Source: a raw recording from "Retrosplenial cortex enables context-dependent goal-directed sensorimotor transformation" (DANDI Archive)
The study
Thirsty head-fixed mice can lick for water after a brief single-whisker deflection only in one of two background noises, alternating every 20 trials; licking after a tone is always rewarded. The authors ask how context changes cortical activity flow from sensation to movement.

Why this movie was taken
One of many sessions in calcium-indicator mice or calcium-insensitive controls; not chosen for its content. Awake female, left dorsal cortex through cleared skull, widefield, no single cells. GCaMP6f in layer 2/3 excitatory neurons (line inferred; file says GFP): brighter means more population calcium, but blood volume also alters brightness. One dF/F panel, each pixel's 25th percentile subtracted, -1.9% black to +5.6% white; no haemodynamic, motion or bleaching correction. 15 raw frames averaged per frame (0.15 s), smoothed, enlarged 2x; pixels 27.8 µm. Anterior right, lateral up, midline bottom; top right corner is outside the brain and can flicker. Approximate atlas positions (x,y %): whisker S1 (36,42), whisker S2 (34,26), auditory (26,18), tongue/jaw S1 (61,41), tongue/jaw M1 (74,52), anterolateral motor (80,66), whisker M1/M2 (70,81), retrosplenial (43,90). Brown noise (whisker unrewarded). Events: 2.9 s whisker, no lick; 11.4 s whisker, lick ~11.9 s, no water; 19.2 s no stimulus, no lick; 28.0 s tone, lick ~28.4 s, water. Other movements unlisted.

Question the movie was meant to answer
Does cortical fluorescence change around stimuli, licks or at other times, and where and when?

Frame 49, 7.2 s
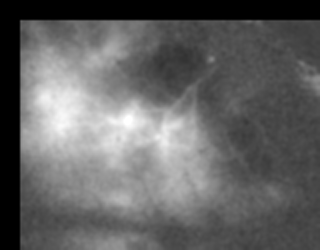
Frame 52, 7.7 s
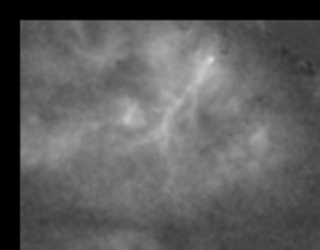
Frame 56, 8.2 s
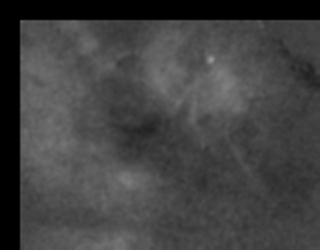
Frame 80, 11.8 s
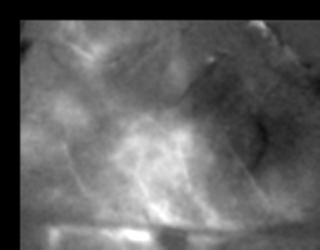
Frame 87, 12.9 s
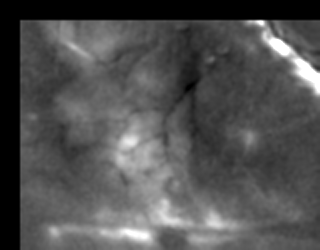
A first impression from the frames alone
Similarly bright bursts leave very different vascular aftermaths: lick-linked bursts are followed by a far deeper vessel-network darkening. Frames: at 7.2 s whisker S1, visual and limb S1 are about as bright as limb S1 at 11.8 s. By 8.2 s they are only mildly dim, and at 9.3 s there is a moderate smooth dark band without a black pial network. After both licks, branching vessels turn black and the tissue between them drops to the display floor (13.5-14.4 s, 29.7-29.9 s). Known: haemoglobin absorption lags activity by about 1-2 s. Inference: the aftermath does not scale simply with peak calcium. Lick or body movement may add a vascular drive (arousal, neuromodulators, systemic blood pressure, or inhibitory or deep-layer neurons not reported here), or burst duration may matter, since the limb burst lasted over 1 s and the 7.2 s one about 0.5 s. The notes treat all dips as one kind and do not explain this gap.

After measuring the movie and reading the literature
Longer cortical bursts leave darker vessels, lick or not
In these mouse brain movies, two equally bright bursts of cortical light were followed by very different amounts of blood-vessel darkening, and across 13 bursts in three mice the darkening followed the total size of the burst about equally well whether or not a lick was recorded.

Two bright events in probable limb cortex were compared: one at 7.2 s that left almost nothing, and one around a lick at 11.7 s, followed by black branching vessels and broad darkening. The contrast is real. Peaks were 3.8% and 4.2%; the first had no dip, the second fell to at least -1.8%, mostly clipped. Vessels measured against nearby tissue stayed level after 7.2 s and darkened about ten quiet-period standard deviations after the lick, so later calcium did not hide it.

The link to licking fails. Both lick bursts of this mouse darkened vessels, but so did two of its four bursts without a listed lick, one just as strongly. Another mouse shows the same at 24 s. Licks outside response windows are not listed, so unrecorded licking remains possible.

Across 13 bursts in three calcium-indicator mice, vessel darkening followed integrated brightness (rank correlation -0.87) and duration (-0.84). This survives leaving out any movie, automatic burst limits and a within-movie permutation test; a listed lick adds nothing beyond it. The lick bursts here lasted more than twice as long as the 7.2 s one. This was the reader's own alternative and, for vessels, largely meets its stated refutation.

Several results count against a simple law. Within movies, peak predicts darkening as well as integral does (-0.90 and -0.92), so only the near-equal peaks of this clip argue against peak. The relation weakens without the four mask-defining bursts (-0.68). The smooth tissue dip does not follow the integral; the 4.8 s and 7.2 s bursts differ at equal integral. One burst had a deep tissue dip without new vessel darkening. Skull-edge movement matched darkening in this mouse but added nothing across bursts. The GFP control also shows bright episodes then dark vessels, so brightness is not purely neuronal; there darkening did not follow the integral (seven events).

Processing cannot easily create the contrast: both bursts share one clip, baseline and scale. Clipping hides the true depth of the lick dip, averaging over 0.15 s is short against these events, and a short excerpt limits the number of bursts and cuts off the last one. Blood absorption is inferred, not measured.

The source-paper passages read do not discuss this. The nearest opened paper, PMC8802326, already reports blood-volume responses to movement that grow with event duration. What remains is a caution: dark periods after long events here need not be neuronal suppression.

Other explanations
1. Movement or arousal adds vascular drive at equal local calcium (about 20% as a main cause).
For: in this mouse skull-edge flicker was strong in 4 of 6 bursts (z 60, 36, 32, 39), the four that darkened vessels most, and low at 7.2 s (2.9). The short, moving 8.5 s burst of rec_16214723 (integral 1.75) darkened vessels more (-0.26) than the still 7.2 s burst (0.01).
Against: over 13 bursts rho is -0.35 (p=0.25), and allowing for integral it is -0.04. Edge flicker is a poor stand-in for body movement, so this does not exclude it.

2. Licking itself is the special drive (about 10%).
For: all 5 bursts with a listed lick darkened vessels (-0.53 to -0.98).
Against: rec_16214723 at 22.5 s and rec_16214550 at 23.85 s, no listed lick, -0.70 and -1.37; no lick effect after integral. Only first licks in response windows are listed, so those two may include unrecorded licks.

3. Later calcium fills in the 7.2 s dip (about 10%). The vessel measure argues against it; it may still affect the tissue dip.

4. Brain movement or focus shift draws false vessels (about 10%). For: edge and midline change at lick bursts; part of the bright vessel phase may be this. Against: the dark phase comes about 1.5-1.8 s after onset and widens into the tissue.

5. Peak brightness rather than integral sets the darkening. Not excluded within movies in general; unlikely for the four bursts here.

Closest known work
Nearest opened paper: PMC8802326 (passages). It states that body movements, twitches and whisking drive strong blood-volume signals, and that their amplitude increases with event duration. Same: duration dependence without a task. Differs: reflectance and vessel diameter during locomotion and whisking, not GCaMP darkening after licks. What is left as new is only this dataset's example and its use as a caution.
- PMC12119086 (opened, passages): GFP signal changes from blood absorption are as large as sensor signals and relate in a complex way to behaviour; licking and chewing are named as strong drivers of brain movement. Differs: visuomotor task, no comparison of bursts with equal peaks.
- PMC9780254 (opened, passages): arteriole dilation grows when stimulation is sustained (5 versus 30 s), amplified by astrocytes. Differs: much longer times.
- PMC4922613 (opened, passages): local and global, pupil-linked haemodynamic parts. Bears on rival 1.
- PMC10592480 and PMC6493772 (abstracts only, not opened): joint neural and haemodynamic mapping; reward-modulated task haemodynamics.

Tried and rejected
- Linear lag model of dips from preceding positive dF/F: poor (r 0.31 in training, 0.13 in lick windows; -0.05 during the lick dip).
- Tissue-dip depth against duration, peak or integral for automatic bursts (n=12): no significant relation (-0.36, 0.22, -0.28). The vessel measure was adopted after this, so it is a second choice of outcome.
- Blocks matched for integral 2.0-2.5 %·s: minima -1.27% (4.8 s), -0.44% (7.2 s), -1.04% (lick). Integral alone does not set tissue dips.
- Integral of only the first 0.6 s: -0.53, p=0.06.
- 'Peak does not matter': withdrawn as a general claim because within-movie centring gives -0.90 for peak.
- Edge movement as predictor: -0.35, and -0.04 after integral.
- GFP, integral against darkening: -0.18, n=7; a null from seven events.
- Vessel nadir after 28 s: clip ends too soon.

